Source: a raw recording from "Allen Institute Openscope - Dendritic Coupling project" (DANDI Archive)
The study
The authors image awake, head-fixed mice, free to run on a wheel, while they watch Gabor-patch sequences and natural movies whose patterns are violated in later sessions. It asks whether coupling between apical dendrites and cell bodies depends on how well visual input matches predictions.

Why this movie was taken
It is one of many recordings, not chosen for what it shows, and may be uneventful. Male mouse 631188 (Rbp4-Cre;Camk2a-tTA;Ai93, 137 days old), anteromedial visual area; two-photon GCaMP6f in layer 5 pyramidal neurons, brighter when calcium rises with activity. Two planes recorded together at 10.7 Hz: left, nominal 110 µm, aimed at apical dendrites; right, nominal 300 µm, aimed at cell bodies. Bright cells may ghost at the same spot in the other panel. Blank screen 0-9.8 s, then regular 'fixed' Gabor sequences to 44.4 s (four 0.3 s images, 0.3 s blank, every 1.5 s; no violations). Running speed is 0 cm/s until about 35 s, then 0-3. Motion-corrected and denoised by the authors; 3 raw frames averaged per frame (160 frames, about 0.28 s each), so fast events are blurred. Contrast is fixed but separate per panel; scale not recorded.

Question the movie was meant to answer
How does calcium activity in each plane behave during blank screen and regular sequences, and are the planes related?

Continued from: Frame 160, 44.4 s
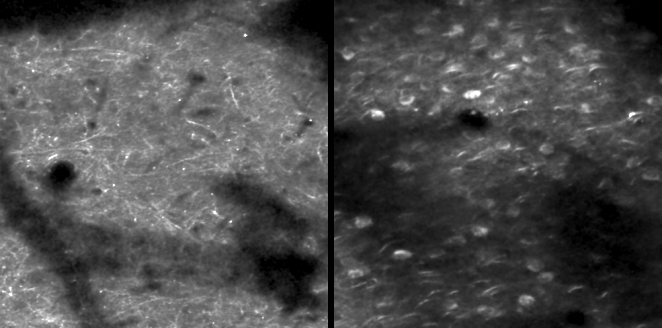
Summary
Layer 5 pyramidal neurons spike, calcium enters, and GCaMP6f brightens, then fades as calcium clears. Some apical dendrites can also generate their own calcium events. Under the blank screen, somata took brief turns, for example at 1.7-3.4 and 6.4 s, until a shared spontaneous event at 8.1-8.7 s lifted several cells and the fine mesh of both planes. During the Gabor sequences, from 9.8 s, strong bursts stayed sparse. Small groups sometimes joined, as at 11.7-12.0, 31.6-32.1, 39.1-39.7 and 40.8-41.6 s, then recovered at different speeds.

Beneath the bursts, the diffuse mesh (fine dendrites, axons and out-of-focus cells) rose and fell with the sequences in both planes. Some shallow branches also lit strongly, one set at 13.1-13.4 and 23.7-24.0 s, another at 28.5, 31.6 and 34.6 s. During slow running, from about 35 s, about three times as much deep tissue was transiently active as during earlier sequences and the mesh was slightly brighter, though a small focal shift may contribute. By 44.4 s the last bursts were subsiding.

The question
The movie answers this partly. Somatic bursts were sparse and staggered in both conditions. The network average, however, followed the stimulus: in 19 of 23 sequences it was higher at 0.5-1.0 s after onset than at onset in each plane, and its 1.5 s rhythm was absent from the blank period. The mean swing was about 3-4% in the deep mesh and 2% in the shallow mesh, and over 10% and about 6% in some early sequences. Vessel shadows in the shallow plane barely changed, so screen light is unlikely. In other work visual neuropil responses are more reliable than those of neighbouring somata (PMC5519560). Spontaneous swings in the blank period were as large, but irregular.

The planes are related. Their mesh rose and fell together. One shallow tuft and a small deep profile fired together twice (correlation 0.98), and another set of shallow segments followed an elongated deep profile at 25.4-34.6 s (0.95). Both exceeded time-shifted controls, which reached about 0.8 and 0.6, and the partners lie in different places, so crosstalk does not explain them. In V1, almost all tuft transients also appear in proximal compartments, while many somatic ones do not reach the tuft (PMC6974354). Here most somatic bursts likewise had no visible shallow partner, but most tufts lie outside this thin plane. Several same-position matches were probably ghosts (8.1-8.4, 21.8, 39.4, 40.2 and 42.2 s). Predictability cannot be tested, because no sequence was violated.

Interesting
1. The two cross-plane pairs are probably parts of single neurons, with moderate confidence; repeated shared input is the alternative, and the deep members may be trunks rather than cell bodies. Tracing sparsely labelled cells while imaging faster would test this.

2. The second pair rose about 0.5 s into a sequence each time, at 25.4, 28.5, 31.6 and 34.6 s, the last three two sequences apart. The lateral-edge soma near the top bursts at 18.2, 39.1 and 40.8 s, each roughly 0.8-1.0 s into a sequence. These could be unreliable responses to particular images, or chance, as they were picked after the fact; confidence is low. Many repeats with shuffled image order, and running accounted for, would separate these.

3. Several somata stay bright throughout, including at 0.0, 19.0 and 44.4 s, and at least two of them, at 6.4 and 8.1 s, still showed transients. Strong expression or raised resting calcium seems likely. Electrical recording, a calcium-independent expression marker, or later staining for cell health would distinguish high expression, sustained firing and poor condition.

